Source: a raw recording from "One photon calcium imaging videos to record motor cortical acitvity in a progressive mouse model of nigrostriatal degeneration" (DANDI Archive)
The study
The authors image motor cortical activity repeatedly, at several ages, in MitoPark mice, which gradually lose nigrostriatal dopamine neurons, and in control mice, during a reach-to-grasp task.

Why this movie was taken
It is one of many sessions in that series, not chosen for its content. Mouse ncb2064, MitoPark, 16-week age point, freely moving; no reach times are given. Excitatory neurons of primary motor cortex (M1), opposite the dominant paw, express viral CaMKII-GCaMP6f, brighter when calcium rises as a neuron fires. The file lists them as layer 5 corticospinal neurons. The view is from the side through an implanted prism lens, with a head-mounted one-photon microscope at 20 Hz. Left: fluorescence with out-of-focus glow; any blood vessels look dark. Right: same field, local dF/F minus its 25 px blur, zeroed at each pixel's 25th percentile, from -0.5% (black) to +6.6% (white); active neurons appear as bright spots, but vessel edges can show with motion or width changes. Field-wide changes are removed on the right. The clip is a 59.45 s excerpt (raw frames 20651-21847 of 24879), 7 frames averaged into each (about 0.35 s), so fast timing is lost. No motion or bleaching correction; scale not recorded; view may be rotated or mirrored.

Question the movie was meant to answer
Which M1 neurons are active during the session, when and how strongly, and does such activity differ with age and between MitoPark and control mice?

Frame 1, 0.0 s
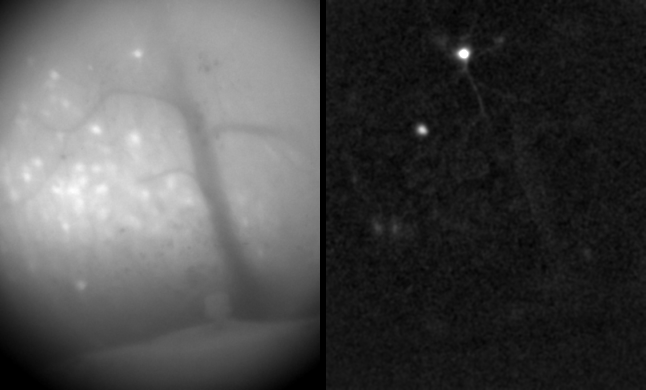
These are excitatory neurons of primary motor cortex, listed as layer 5 corticospinal cells, whose axons carry motor commands to the spinal cord. When such a cell fires, voltage-gated channels admit calcium; GCaMP6f binds it and brightens, then dims over a few hundred milliseconds or more as calcium is pumped out, so each signal reports recent spiking. In MitoPark mice, progressive loss of midbrain dopamine neurons should alter basal ganglia output to motor cortex and probably dopamine's direct action there. The recording asks which cells fire, when and how strongly; one mouse at one age cannot show a disease effect.

Activity is sparse now. Dozens of cell bodies, densest to one side of a large branching vessel, glow in raw fluorescence, but only two rise strongly above their own baseline. The stronger one also has calcium signal in a thin process running away from its soma and in fainter ones beside it, probably dendrites invaded by back-propagating spikes. A second soma is moderately active, and two neighbours within the dense cluster are weakly so. The other glowing cells are probably near their resting level, their raw brightness reflecting GCaMP expression, resting calcium and out-of-focus light. Both strong signals may already be under way, since no onset is visible yet.

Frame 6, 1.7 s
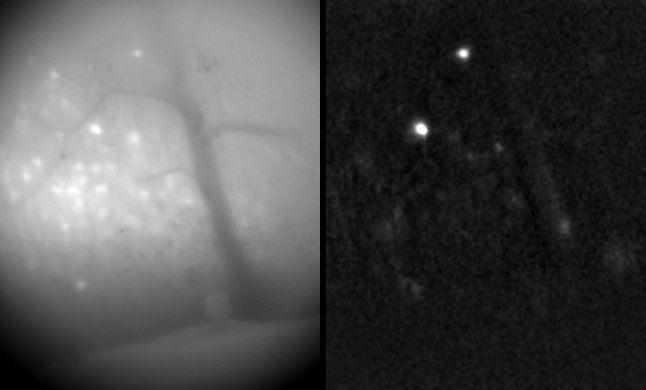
Activity passes from one neuron to another. The second soma, moderate at first, brightens from about 0.7 s and is still strong at 1.7 s, in the raw fluorescence too, so it has probably fired a further burst or train of spikes, adding calcium faster than its pumps remove it. A faint process leaving this soma becomes visible from about 1.0 s, probably a dendrite filling with calcium as spikes propagate back into it.

The first neuron is meanwhile recovering. Its dendrite-like process has nearly vanished by 0.7 s, while its soma dims slowly and stays well above baseline. Thin processes, with more membrane per volume, generally clear calcium faster, but a weak signal also sinks into noise sooner. The opposite trends argue against a shared input driving both cells at once.

The weak cluster pair fades. Faint new spots at 1.7 s may be weak activity, but those along the large vessel could reflect its motion or width.

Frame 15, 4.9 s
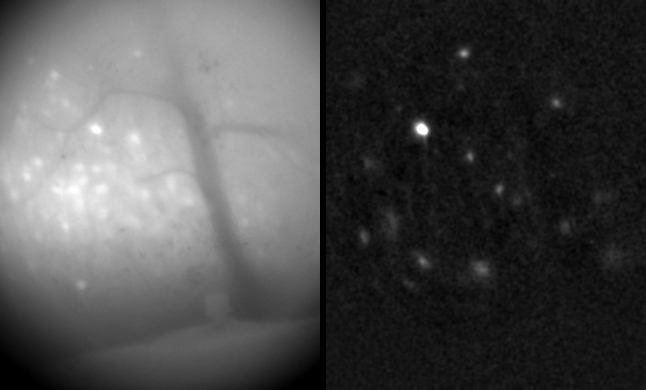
The active set widens: one neuron keeps firing, another recovers, and several more join weakly. The second neuron stays far above baseline throughout. Its dendrite-like process is faintly visible to 2.8 s, lost by 3.5 s as the soma signal contracts slightly, then visible again by 4.9 s as the soma strengthens. This probably marks a lull in spiking followed by renewed firing that sends calcium back into the dendrite.

The first neuron declines over the whole interval but is still above baseline at 4.9 s. Its fall is smooth, with a time constant of about 3-4 s and no visible step up. GCaMP6f usually decays faster after a brief burst, so a heavy calcium load is probably clearing slowly; sparse further spikes could also slow the fall.

A cell beside the large vessel and one at the cluster's outer edge are active on and off from about 2 s. Between 4.2 and 4.9 s, compact spots strengthen between the second neuron and the vessel and on the vessel's far side, with broader ones below the dense cluster. The tissue is nearly still then, so these are probably real cells, the broad ones out of focus. Their near-coincidence could reflect shared input, perhaps around a movement, but behaviour is unknown.

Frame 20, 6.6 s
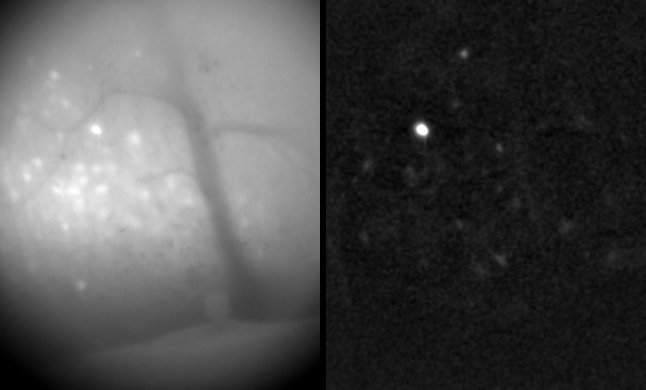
The wider group of weakly active cells reaches its greatest overlap, then falls quiet while the second neuron keeps firing. At 5.2 s about a dozen small somata are above baseline together, scattered across the cluster, the vessel's near side and beyond it, with hardly any tissue motion. Their peaks differ: cells below the dense cluster are already declining from 4.9 s, one between the second neuron and the large vessel peaks near 5.2 s, its neighbour closer to the vessel near 5.9 s, and one beyond the vessel is still high at 5.6-5.9 s. The overlap allows a shared input, perhaps during one behavioural episode; the stagger means it did not drive every cell at the same instant. Fading over about a second fits GCaMP6f decay once spiking stops.

The vessels are not outlined until 6.3 s, so motion is an unlikely cause of the earlier spots; that brief tissue shift does make new weak spots at 6.3 s unreliable.

The second neuron remains far above baseline, its dendrite-like process faintly visible, so its spiking probably continues. The first neuron keeps dimming, losing about a third of its remaining signal.

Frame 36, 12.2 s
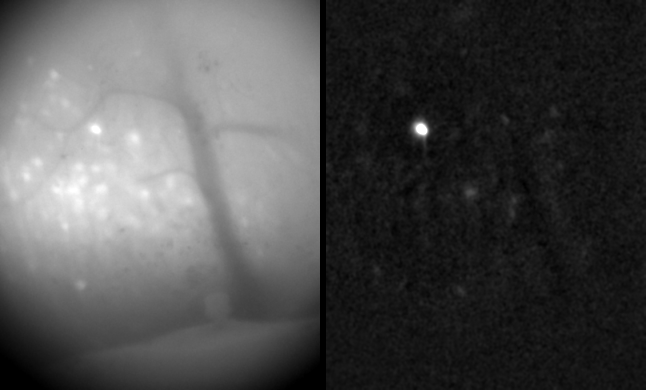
The second neuron goes through another lull and renewed firing, while weaker neighbours take short turns. Its soma signal contracts to a low at 8.4 s as its dendrite-like process is lost, then strengthens from about 8.8-9.1 s, with the process clearly visible again at 10.1 s and still clear at 12.2 s. This repeats the earlier dip and recovery, supporting spike-driven dendritic calcium and suggesting firing that waxes and wanes rather than one long decay.

The first neuron finally sinks to near baseline by about 11 s, so its spiking has probably stopped or become very sparse.

A cell beyond the large vessel brightens from 8.0-8.4 s, peaks near 9.4-9.8 s and is nearly gone by 11.2 s. Two adjacent spots on the vessel's near side, probably neighbouring somata, are also active: one strongest near 9.1 s, the other at 10.5 s, both fading by 12.2 s. The vessel edge shows at 10.5 s, indicating motion or a width change, but the pair is still bright at 11.2 s without it, favouring real activity.

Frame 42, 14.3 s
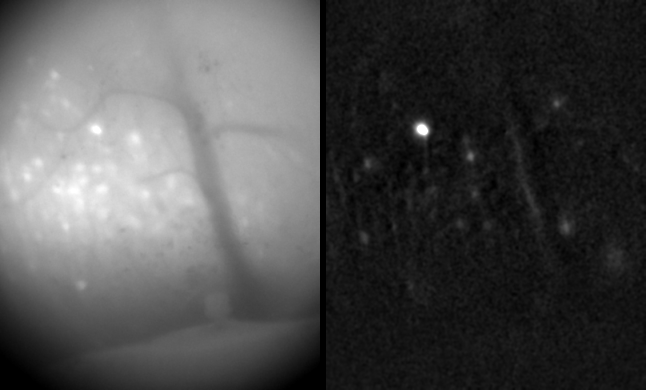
A new group of neurons is recruited while the second neuron stays strongly active. Its dendrite-like process shortens and is almost lost by 13.3-13.6 s, then returns as a long faint line at 14.3 s, the third such cycle. Tissue motion at 14.3 s may exaggerate the line, but the soma signal is already growing at 14.0 s, before the shift, so another lull and renewed spiking remain the likelier reading.

A soma between this neuron and the large vessel peaks around 12.6-12.9 s and fades over about 1.5-2 s, as might follow a short burst. As it declines, its neighbour nearer the second neuron appears at 13.6 s and strengthens to 14.3 s. By 14.0 s two cells at the outer side of the dense cluster and one beyond the vessel have joined. A broad signal farther beyond, present from 12.9 s, is probably an out-of-focus cell.

Tissue shifts outline the vessel at 12.6 and 14.3 s, so streaks and spots first seen then are doubtful. Cells already rising at 13.6-14.0 s, when the outline is faint or absent, are more convincing.

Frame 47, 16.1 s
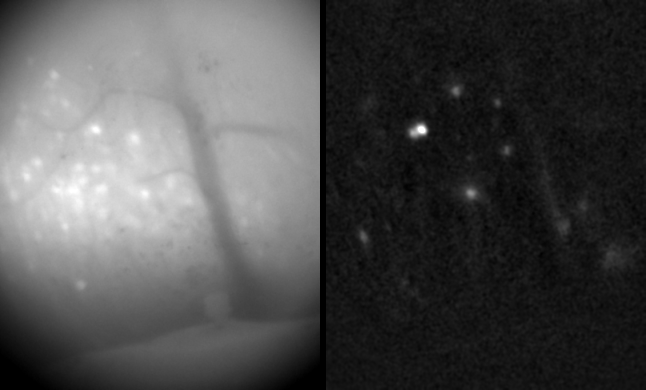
Activity moves to a new set of neurons as the second neuron slips into another lull. Its soma is still the strongest but contracts by 16.1 s, so its spiking has probably slowed. Its dendrite-like process shortens from 14.7 s and is gone by about 15.4 s.

A signal touching this soma emerges from 15.0 s and strengthens as the second neuron weakens. These opposite trends favour a separate neighbouring cell, although a proximal dendrite cannot be excluded.

The soma between the dense cluster and the large vessel that fired at 12.6 s had nearly recovered by 15.0 s; it rises again from 15.4 s and is clear in raw fluorescence by 16.1 s, suggesting a second, slightly stronger burst. Three smaller spots nearby join from 15.0-15.4 s. Tissue motion is marked at 15.0-15.7 s, but these signals outlast it, supporting real activity.

The 14.3 s group mostly fades, though one outer-cluster cell persists. An isolated cell below the cluster peaks briefly at 14.7-15.0 s.

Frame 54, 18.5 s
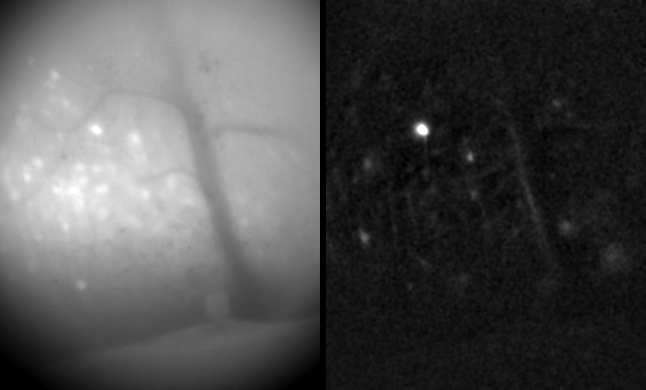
The second neuron's lull deepens, then firing resumes. Its soma contracts to a low near 17.1 s, then strengthens from 17.5 to 18.5 s and brightens in raw fluorescence too. A dendrite-like process, barely detectable at 18.2 s, is visible at 18.5 s, probably from back-propagating spikes, although tissue motion then also draws out other streaks.

The signal touching this soma fades through 16.8 s and is nearly gone by 17.5 s, before the soma has fully rebounded. A proximal dendrite should have refilled with it, so a separate neighbouring neuron is now more likely.

The soma between the dense cluster and the large vessel decays over about 2 s, consistent with calcium clearance after its burst. A smaller cell closer to the second neuron, the one active at 13.6-14.3 s, emerges again at 17.5 s and strengthens. One beyond the vessel peaks around 17.5-18.2 s, then dims as the vessel outline sharpens, favouring real activity. Two spots below the cluster are brief, at 17.8-18.2 s, while the outer-cluster cell remains active.

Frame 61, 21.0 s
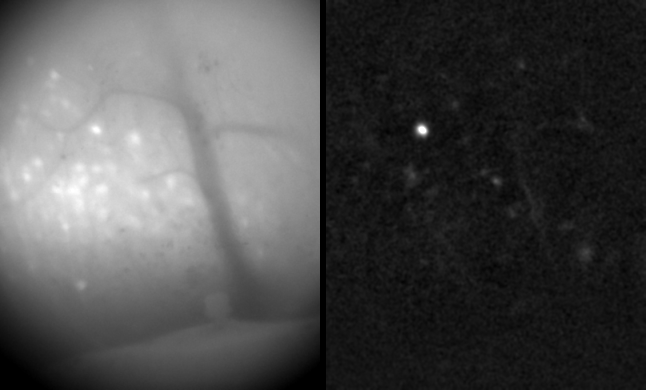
The second neuron's renewed firing picks up once more, then winds down, while the weaker active set changes over around it. A short stretch of its dendrite-like process is still faintly visible at 18.9 s with almost no vessel outline, supporting the calcium return I described at 18.5 s. Soma and process both strengthen at 19.6 s, probably a further run of spikes, although the tissue shifts slightly then. The process is barely detectable by 20.3 s and the soma signal contracts to 21.0 s. Spiking has probably slowed again, though the cell remains far above baseline, and earlier lulls reversed.

The smaller cell nearby fades from 18.9 s and is gone by 20.3 s. The persistent outer-cluster cell also nearly disappears then, ending several seconds of activity. A cell beyond the large vessel rebrightens at 19.2-19.6 s and decays; tissue motion makes the size of that rise uncertain.

With motion much weaker at 20.3 s, two adjacent spots on the vessel's near side and a diffuse cell at the cluster edge are visible. The pair fades by 21.0 s as another cell between them and the second neuron strengthens, again suggesting staggered, brief firing.

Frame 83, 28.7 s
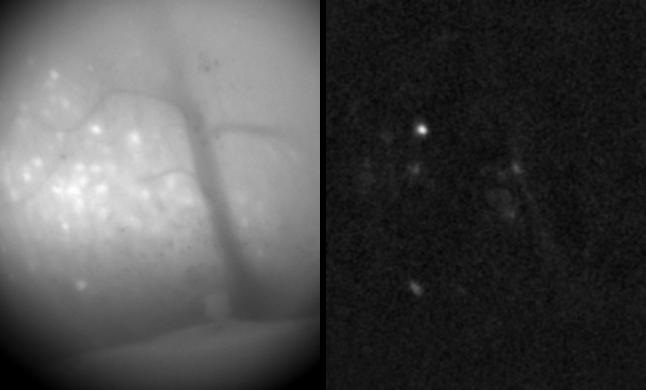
The second neuron completes another lull and rebound, then weakens again with one partial recovery. Its soma dims to 22.4 s, is strong again by 23.4 s and stays so through 26.2 s, falls to 27.3 s, recovers slightly at 28.0 s and by 28.7 s is back to about the 22.4 s level. It probably resumed spiking after the lull and is now firing little enough for calcium pumps to win, though it remains well above baseline. A line below it is visible at 25.2 s with the tissue nearly still, so it is probably its dendrite refilled by back-propagating spikes.

Other cells keep taking turns: two neighbours at the cluster's outer edge, one at 22.4 s and the other at 23.4-24.8 s; a compact cell beyond the vessel at 24.8 s; one between cluster and vessel at 26.2 s; then several at 27.3 s, of which a soma just below the second neuron becomes much the strongest at 27.6-28.0 s. An isolated cell below the cluster peaks at 28.3 s and is still visible at 28.7 s, when most others have faded. Such turnover suits brief, cell-specific bursts. The ring-like signal near the vessel may be an out-of-focus cell; the tissue hardly moves then.

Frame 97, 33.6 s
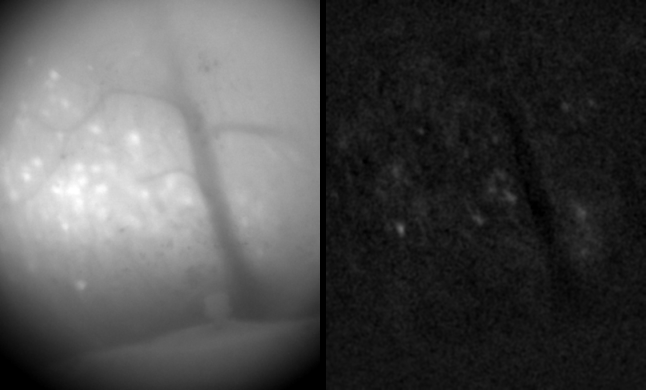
The second neuron finally falls nearly silent, ending about half a minute of strong activity. Its soma dims steadily from 28.7 s without the rebound that ended earlier lulls, is weak by 31.8 s and barely above baseline at 33.6 s; it also fades in raw fluorescence. The fall is smooth, with a time constant of about 3 s, as slow as in the first neuron and slower than GCaMP6f usually decays after a brief burst. The heavy calcium load is probably clearing slowly, though spiking that thins out gradually could look the same.

Around it, other cells stay brief. The isolated cell below the cluster fades by 29.4 s as its neighbour rises, peaks near 30.4 s and is gone by 31.1 s. At 30.1 s, with little tissue motion, several compact somata brighten almost together, one in the cluster beside the second neuron and two between it and the large vessel. A soma beside the ring-like signal, at the position of one that fired at 10.5 s, peaks at 30.4 s and decays by 32.9 s, favouring neuronal activity there over motion alone. Another, nearer the second neuron, is active briefly at 31.5-32.5 s.

At 33.6 s the vessel darkens sharply, from motion or widening, so the new weak spots beside it and the broad signal beyond are doubtful; the compact one at the cluster's lower edge is likelier a cell.

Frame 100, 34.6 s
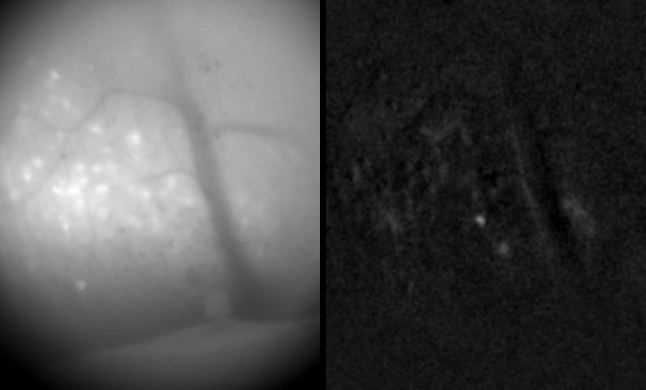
A neuron between the dense cluster and the large vessel fires a burst as other cells fall quiet. Its soma is faint at 33.6 s, strong by 33.9-34.3 s and slightly weaker at 34.6 s. A rise this fast suggests closely spaced spikes loading calcium faster than pumps clear it. A faint process leaves the soma at 33.9-34.3 s, when the vessel is barely outlined, so it is probably a dendrite carrying back-propagating spikes. This cell has shown no clear activity earlier in the clip, so a new neuron has been recruited.

The cell at the cluster's lower edge fades within about a second, fitting GCaMP6f decay after a short burst. A compact soma appears within the ring-like signal at 33.9 s and is nearly gone by 34.3 s. The broad signal beyond the vessel, which I doubted, is probably neuronal, since it persists and strengthens without a vessel outline.

Tissue motion returns at 34.6 s, making new streaks unreliable; a compact spot below the bursting cell, away from vessel edges, may be another neuron starting to fire.

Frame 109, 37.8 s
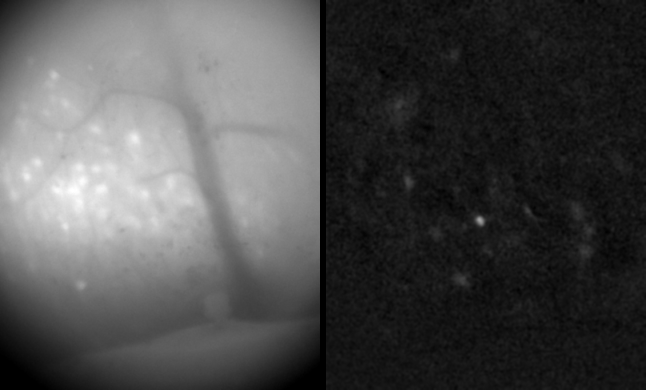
The bursting neuron between the dense cluster and the large vessel fires again after a lull. Its soma dims through 35.7 s and is faint at 36.4-36.7 s, then is strong by 37.1 s and still strong at 37.8 s. That abrupt return needs new spikes, since calcium clearance alone can only lower the signal. No dendrite-like process is evident this time.

During this lull, a neighbouring soma slightly nearer the second neuron peaks at 36.4 s and fades by 37.1 s. The alternation shows that nearby cells need not fire together, but does not establish that one inhibits the other.

A compact cell beyond the vessel is strong at 36.4-37.1 s, then only weaker spots remain there. An outer-cluster cell is brief at 36.7 s; by 37.8 s another cluster cell and one below the cluster have risen, with little tissue motion.

The spot I suggested was starting to fire at 34.6 s vanishes along with the motion streaks by 35.7 s, so it remains uncertain.

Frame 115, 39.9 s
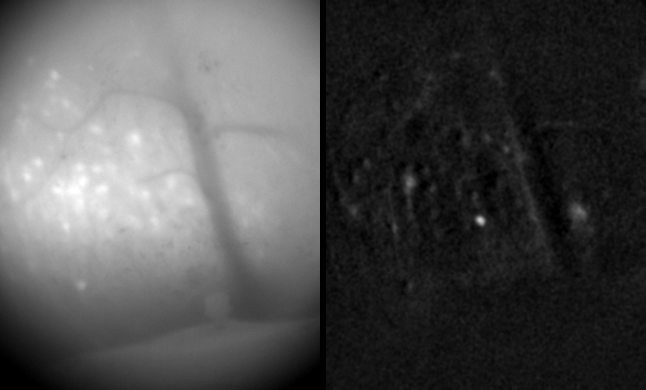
The bursting neuron between the dense cluster and the large vessel dips and fires again. Its soma dims to 38.5-38.8 s, then recovers and is strongest at 39.5-39.9 s, so new spikes have probably overtaken calcium clearance. During the dip, a soma right beside it emerges at 38.1 s, peaks at 38.5 s and is nearly gone by 39.9 s. It lies closer than the neighbour that peaked at 36.4 s, so it is a third cell, seen only weakly then. Two different neighbours have now fired during this neuron's dips, which shows independent firing at close range but still does not show inhibition.

The cluster cell that was rising at 37.8 s stays active. A thin process below it remains faintly visible at 38.8 s with almost no vessel outline, so it is probably a dendrite, though motion may exaggerate it later.

Beyond the vessel, one broad signal grows to 38.8-39.5 s and then weakens as the lower spots fade, suggesting one slightly out-of-focus cell outlasting its neighbours. The cell below the cluster fades by 38.8 s. Marked tissue motion at 39.9 s makes the new spots and streaks unreliable.

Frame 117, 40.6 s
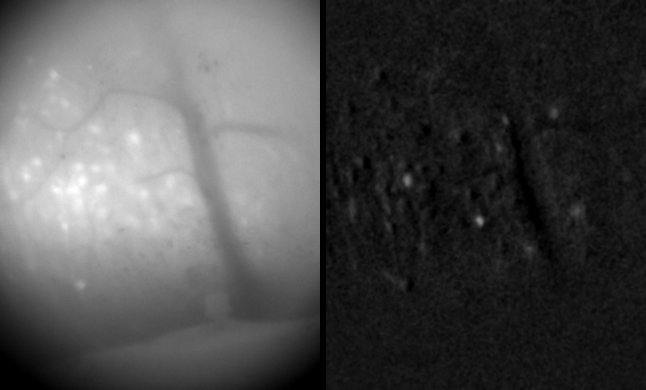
The bursting neuron between the dense cluster and the large vessel starts to recover again. Its soma signal contracts steadily from 39.9 to 40.6 s but stays well above baseline, so its spiking has probably slowed enough for calcium clearance to win. The broad cell beyond the vessel fades over the same interval, late in its several-second activity.

The cluster cell keeps a clear soma signal, no weaker than before. The process below it is faintly visible at 40.2 s and no longer distinct at 40.6 s, but the tissue swings back the other way then and nearby streaks reverse from light to dark, so this loss says nothing about calcium in the dendrite.

A compact spot beyond the vessel, beside its side branch, is barely visible at 40.2 s and clear at 40.6 s, probably a neuron starting to fire. Two spots along the vessel's near side, one from 40.2 s and a lower one at 40.6 s, are less certain because the vessel edge is moving or changing width.

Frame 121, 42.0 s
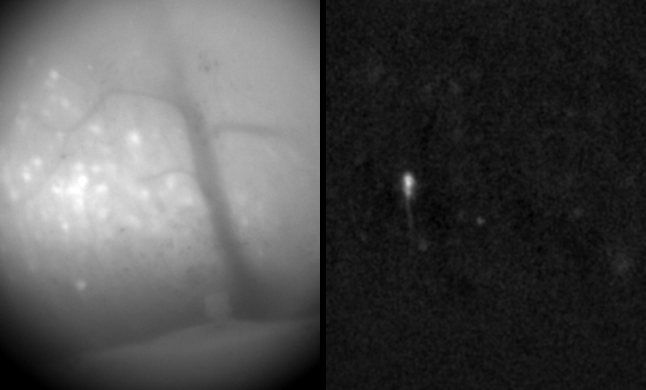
The cluster cell goes from steady activity to a strong train of firing while the neurons around it recover. Its soma climbs over about a second, from 40.6 s to 41.6 s, and stays strong at 42.0 s, so spikes probably keep arriving before calcium can be cleared. The signal extends first into the base of the process below the soma, then along a thin line at 41.6 s that is clear at 42.0 s with the vessel outline gone. This strongly supports my reading of that process as a dendrite, probably filled by back-propagating spikes. A faint spot near its far end could be another dendritic segment or a separate cell.

The bursting neuron between cluster and vessel keeps dimming and is weak by 42.0 s, with no rebound. The spot beside the side branch fades by 41.6 s; because it persists at 40.9 s with little motion, it was probably a brief burst. The spots along the vessel's near side fade with the first motion episode and remain doubtful.

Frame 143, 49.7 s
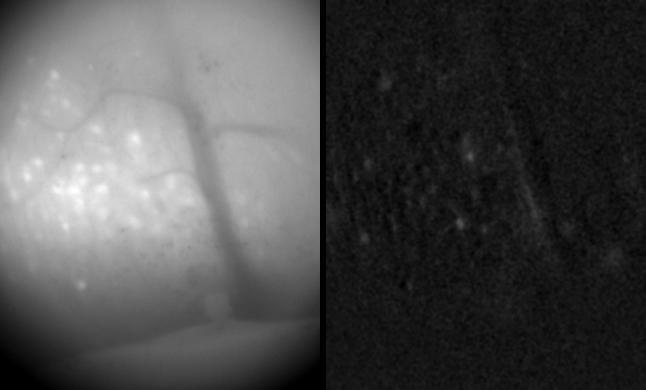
The cluster cell stops firing strongly and recovers, and activity passes to brief events in one cell after another. Its soma is still strong at 43.4 s, clearly weaker at 44.4 s, faint at 45.5 s and near baseline by about 47 s, so spiking probably fell away and calcium cleared with a time constant of about 2-3 s. Its thin dendrite is last distinct near 43.0 s and absent at 44.1 s in nearly still tissue, before the soma fades, as in the first neuron.

A soma between the first and second neurons fires at 44.1-44.8 s, with a thin process at 44.1 s that is probably its dendrite. Strong tissue motion at 45.8 s gives cells across the cluster paired light and dark edges, so none of those spots is evidence of firing. In stiller tissue, a soma below the cluster's vessel-facing side is bright at 46.2 s, then two somata between cluster and vessel at 47.2 s, weak by 48.3 s. The upper is the one that fired at 12.6 and 16.1 s; the lower lies beside, not on, the earlier bursting neuron. Their parallel decay allows shared input but does not prove it.

An isolated cell beyond the second neuron, on the side away from the vessel, peaks at 48.6-49.0 s. The broad signal beyond the vessel persists, supporting an out-of-focus cell. Of two compact spots at 49.7 s, the one nearer the second neuron was up from 49.0 s, before motion returned, so it is probably real.

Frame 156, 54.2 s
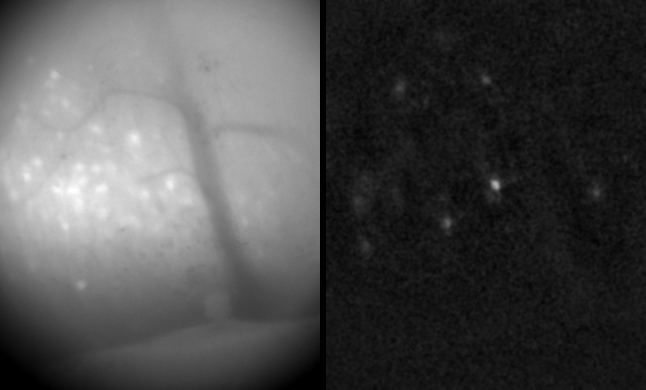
Activity falls to one of its quietest points in the clip, then a scattered group of neurons is recruited within about a second. The lower spot from 49.7 s peaks at 50.0 s, is still strong at 50.4 s and is reduced to a diffuse remnant by 51.1 s, fitting a brief burst followed by calcium clearance; the upper one simply fades. A compact signal beside the large vessel lasts from 51.8 to 52.8 s and is gone by 53.5 s. It is present at 51.8 s with almost no vessel outline, so it is probably a neuron.

Two diffuse signals appear between cluster and vessel at 53.5 s. By 54.2 s one soma there, next to the vessel-side signal, is strongly active, while weaker cells join below it, at the cluster's outer edge, farther above and beyond the vessel. The vessel is not outlined then, favouring real firing. Their near-coincidence is compatible with shared input, perhaps around a movement, but unequal strengths and unknown behaviour leave chance overlap of separate bursts possible.

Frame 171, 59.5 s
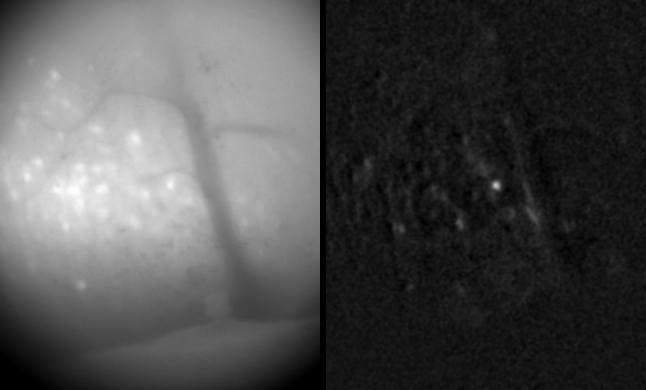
The recruited group reaches its peak and then recovers, led by the soma between cluster and vessel that was already strong at 54.2 s. It brightens sharply by 55.3 s, in raw fluorescence too, and stays high to 57.7 s, probably through a sustained spike train. A thin process leaving it is clear at 55.3-56.0 s and shortens by 56.7 s, while the soma is still bright. With no vessel outline then, it is probably a dendrite filled by back-propagating spikes and cleared first, as in earlier cells.

A soma toward the cluster strengthens from 54.6 s, just as its lower neighbour peaks and begins to fade. Diffuse outer-cluster signals, probably out-of-focus cells, strengthen to 56.0-56.7 s. This overlap without motion allows shared input, but fewer cells are up together than at 5.2 s and their onsets and durations differ, so chance overlap of long bursts is an equally good account.

From 57.7 s the group fades; only the leading soma remains clearly active at 59.5 s, its spiking probably thinning out. Vessel-edge motion then makes the new spots and streaks unreliable.

